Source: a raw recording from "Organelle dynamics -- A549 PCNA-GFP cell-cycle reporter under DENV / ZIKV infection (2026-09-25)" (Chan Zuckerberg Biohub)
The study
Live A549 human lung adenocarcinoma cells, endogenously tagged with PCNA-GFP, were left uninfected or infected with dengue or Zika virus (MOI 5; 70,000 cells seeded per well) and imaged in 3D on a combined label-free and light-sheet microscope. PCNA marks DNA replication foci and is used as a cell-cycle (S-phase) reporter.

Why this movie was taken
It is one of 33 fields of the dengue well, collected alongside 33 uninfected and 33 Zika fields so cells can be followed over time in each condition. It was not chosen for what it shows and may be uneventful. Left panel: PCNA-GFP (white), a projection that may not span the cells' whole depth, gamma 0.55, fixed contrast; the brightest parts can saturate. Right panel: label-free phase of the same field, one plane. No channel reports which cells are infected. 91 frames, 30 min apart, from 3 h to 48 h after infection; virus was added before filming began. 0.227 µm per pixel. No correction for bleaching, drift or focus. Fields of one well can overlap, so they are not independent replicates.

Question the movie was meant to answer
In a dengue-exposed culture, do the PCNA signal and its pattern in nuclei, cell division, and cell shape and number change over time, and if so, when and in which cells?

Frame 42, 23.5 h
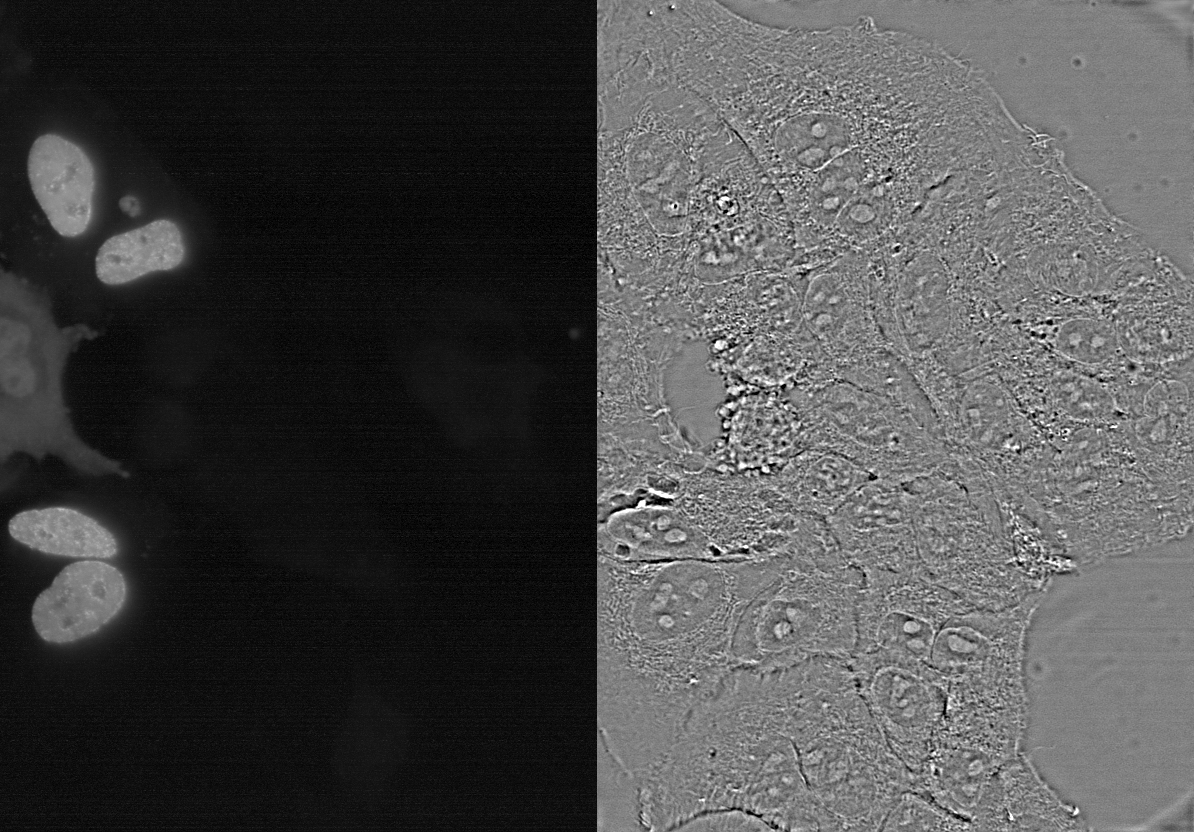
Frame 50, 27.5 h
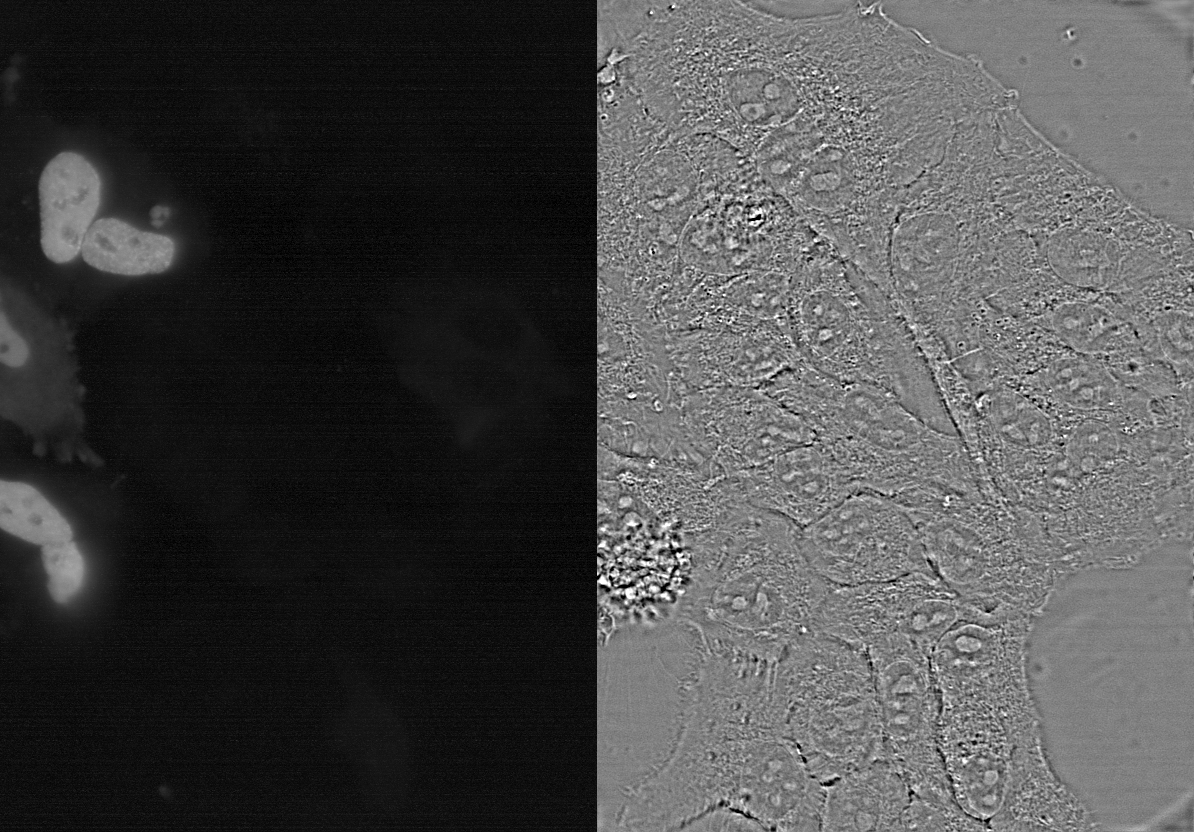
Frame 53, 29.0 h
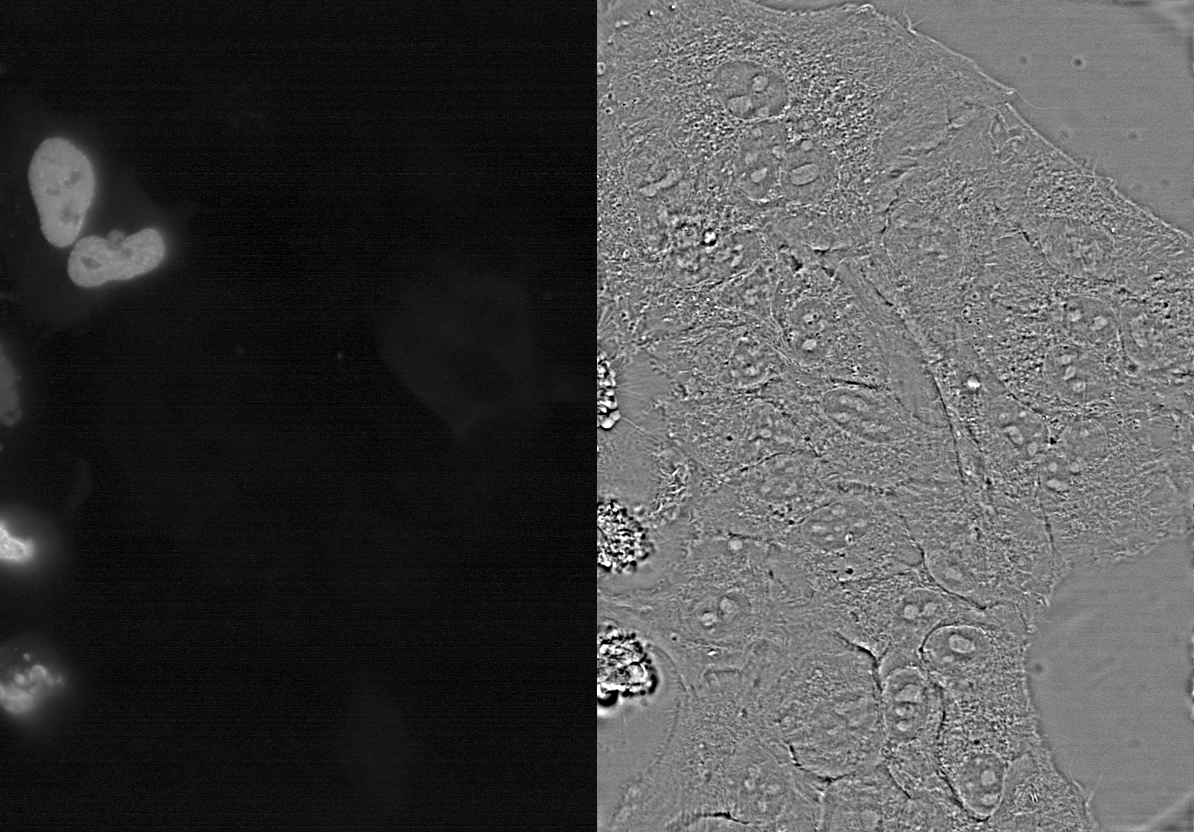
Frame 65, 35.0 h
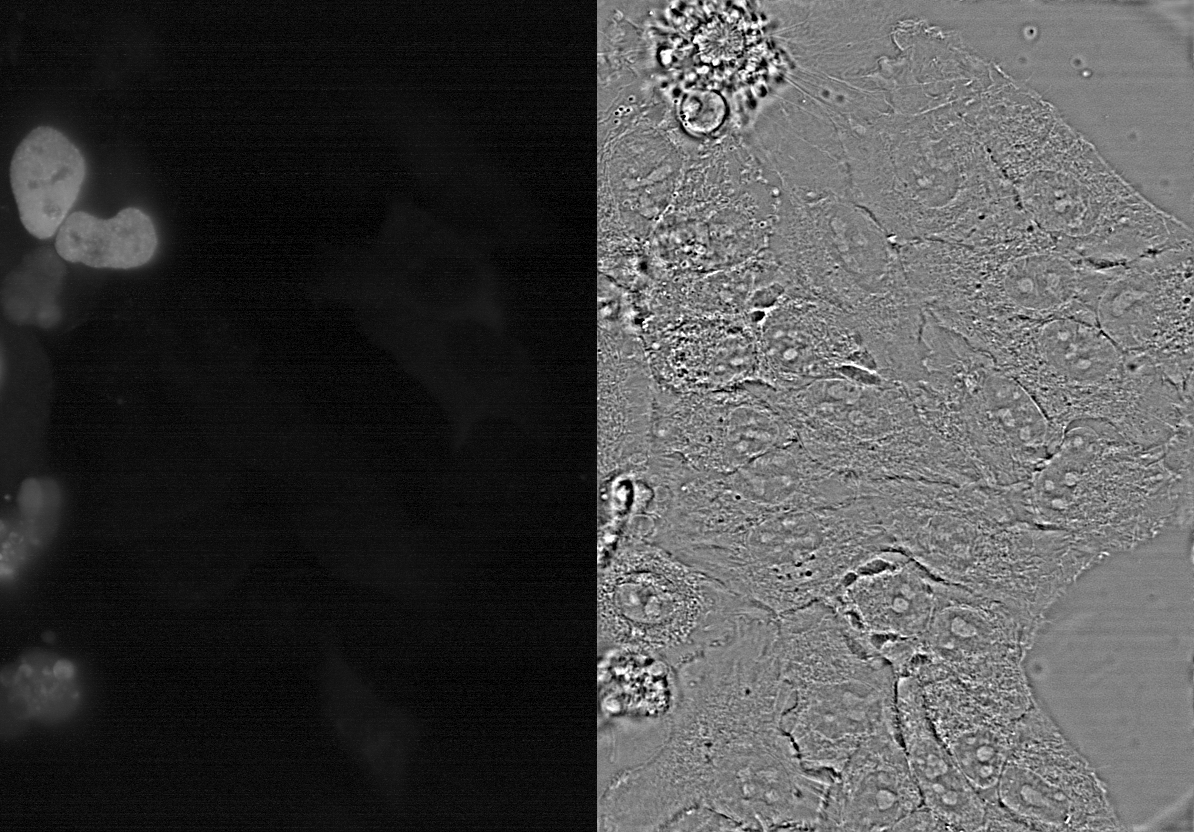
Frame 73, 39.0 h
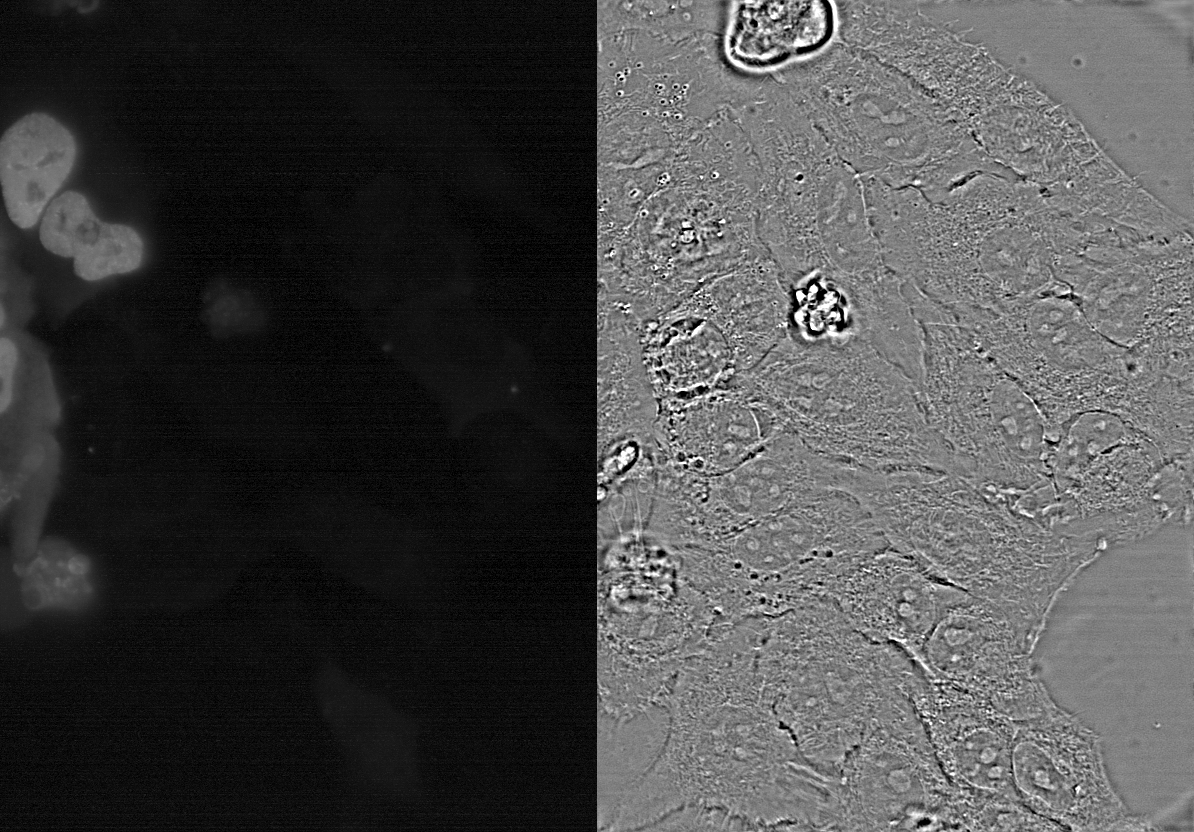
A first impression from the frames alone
Sister cells complete most or all of S phase but remain undivided for about 24-25 h. Seen: the first daughter loses its peripheral late-S clusters at 21.5-22.5 h and stays diffuse with clear nucleoli to 48 h; its sister follows at about 24 h. Their mother divided roughly 2 h after losing foci. Neighbours, including GFP-poor cells, keep dividing to 45.5 h. Established: DNA damage or replication stress can hold cells in G2, and flavivirus infection can perturb the cycle. Inference: a shared, heritable or locally induced G2 arrest, possibly with exit to a tetraploid G1-like state. Two sisters are not independent, and infection is unmarked.

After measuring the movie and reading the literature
Sister cells stop DNA copying, then never divide
In a dengue-exposed culture two sister cells lost their DNA-copying spots and then stayed alive without dividing for about a day, but other cells in the same well still divided, and neither a dengue cause nor complete DNA copying is shown.

First, what could not be tested and what failed. Infection and DNA content are unmarked, so neither dengue as the cause nor a 4N state can be shown. My first draft claimed that no dengue cell leaving S phase late divided; a full audit found one that did, with last foci at 44 h and a metaphase-like plate two hours later.

What is seen is still clear. The mother divided about 2-2.5 h after losing her replication foci. Her two daughters showed S-phase foci, lost them at about 22 and 24 h, and in every later frame remained interphase, alive and undivided for about 26 and 24 h. One nucleus later became multilobed. In 0225 one more nucleus behaved this way for 28 h. That is three nuclei, two lineages, among 15 dengue S-exits followed. In two uninfected fields 13 of 13 entered mitosis within 7.5 h; in one Zika field 3 of 3. After 20.5 h the contrast is 1 of 8 dengue against 8 of 8 uninfected, but four of the eight died within 1-6 h, the sisters prompted the question, and without both groups the difference vanishes (1/2 v 8/8, p=0.20). One well per condition was sampled.

Did they finish copying DNA? Endogenous PCNA granularity should peak at the end of S. It does in the 13 measured cells that divided (0.137-0.245), whereas seven measured non-dividing dengue cells, the sisters included, lost their foci from a weaker pattern (peak 0.094-0.134). In two other dengue cells foci vanished for about two hours and returned. So loss of foci may mark stalled or incomplete replication rather than completed S. This cut was found after looking and is narrow.

Could the data processing produce it? The projection may miss part of a nucleus's depth, gamma compresses contrast and bright spots can saturate, so weak granularity or a short gap in foci could partly be optical. It cannot easily hide mitosis, which disperses GFP through the cell and is visible in phase. Crisp foci in a neighbour at f78-84 argue against lost focus; bleaching could contribute to the PCNA decline.

Best reading: mitosis failed after troubled late S phase, giving G2-like arrest or mitotic bypass. This is known from drug and oncogene stress, nearest in PMC9511499. Size is not evidence, since control G2 nuclei are as large. GFP-poor neighbours divide to 46 h, and an uninfected giant nucleus stayed diffuse for at least 19 h. Spontaneous or inherited damage is as likely as dengue. What is left as new is only its occurrence in a dengue-exposed well.

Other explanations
1. Spontaneous or inherited damage or polyploidy, unrelated to virus (about 35%). For: sisters share a mother; an uninfected giant nucleus in 0350 stays diffuse f11-49 (at least 19 h), then shows foci (its earlier S phase was not seen). Against: 13/13 followed control S-exits entered mitosis. 
2. Stress from dying neighbours, interferon or crowding (part of the 35% for exposure; not separable). Against: GFP-poor neighbours divide to 46 h. 
3. Foci lost without finishing S: stalled replication or PCNA unloading (about 40%; compatible with the best explanation and may be its first step). For: no coarse terminal pattern; in two other dengue cells foci vanish for about 2 h and return, LLtop f34-37 (0.107 to 0.056, back to 0.092) and 0269-left f73-77 (0.135 to 0.051, back to 0.10-0.14). That makes 'last foci' an unsafe end of S in this well, and makes re-replication in 0269-left only one option. 
4. Missed mitosis then long G1 (under 3%): every frame viewed. 
5. Focus or projection hiding foci (about 7%): see full report. 
6. Phototoxicity (about 10%): controls on the same schedule divide, but infected or brighter cells may be more sensitive.

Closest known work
NEAREST OPENED: PMC9511499 (passages). Etoposide-stressed RPE cells skip mitosis into a G1-like 4N state; 5 of 117 re-enter S (PCNA foci) after 15-30 h without mitosis. Same: PCNA-tracked undivided state after replication stress. Differs: drug, RPE, DNA content and markers measured, no virus. 
PMC12316910 (opened, passages): G2 damage drives p53/p21-dependent collapse to tetraploid G1; without p53 or p21, up to about 20 h hold then mitosis. hTERT-RPE1. 
PMC7619399 (opened, passages): cyclin E replicative stress, G2 arrest, bypass, endoreduplication in U2OS. 
PMC5464964 (opened, passages): endogenous PCNA; granularity peaks at end of S and falls at S/G2, and PCNA falls on cell-cycle exit. It supports the measure and the weak-terminal-foci point. 
PMC9093132 (opened, passages): Zika in neural progenitors causes unscheduled mitotic entry without checkpoint activation, the opposite direction. 
PMC5418196, PMC5364389 (abstracts only): exit decision in G2; mother's damage affects daughters' next G1. 
LEFT AS NEW: only that such cells occur in a dengue-exposed A549 well, as 3 nuclei in 2 lineages. My 10 searches found no dengue report, but they cover titles and abstracts of open papers only.

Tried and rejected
Retracted: 'no late dengue cell divided' (0/7), replaced by 1/8. Retracted: enlargement as a sign of abnormality, as control G2 nuclei are as large or larger. Downgraded: 'completed S'. Missed division rejected. Not counted: 0225's pair of small diffuse nuclei and other nuclei whose S phase was not seen, multinucleate control cells in 0350, GFP-poor cells. Tracking failed for several nuclei (two dengue dividers and one dying cell unmeasured; LL cells merged f40-44; sister 2 merged at f46), so times were read by eye to about 1 frame, by a reader who knew the condition. 0269-left briefly carries a bleb or neighbour at f72-77.

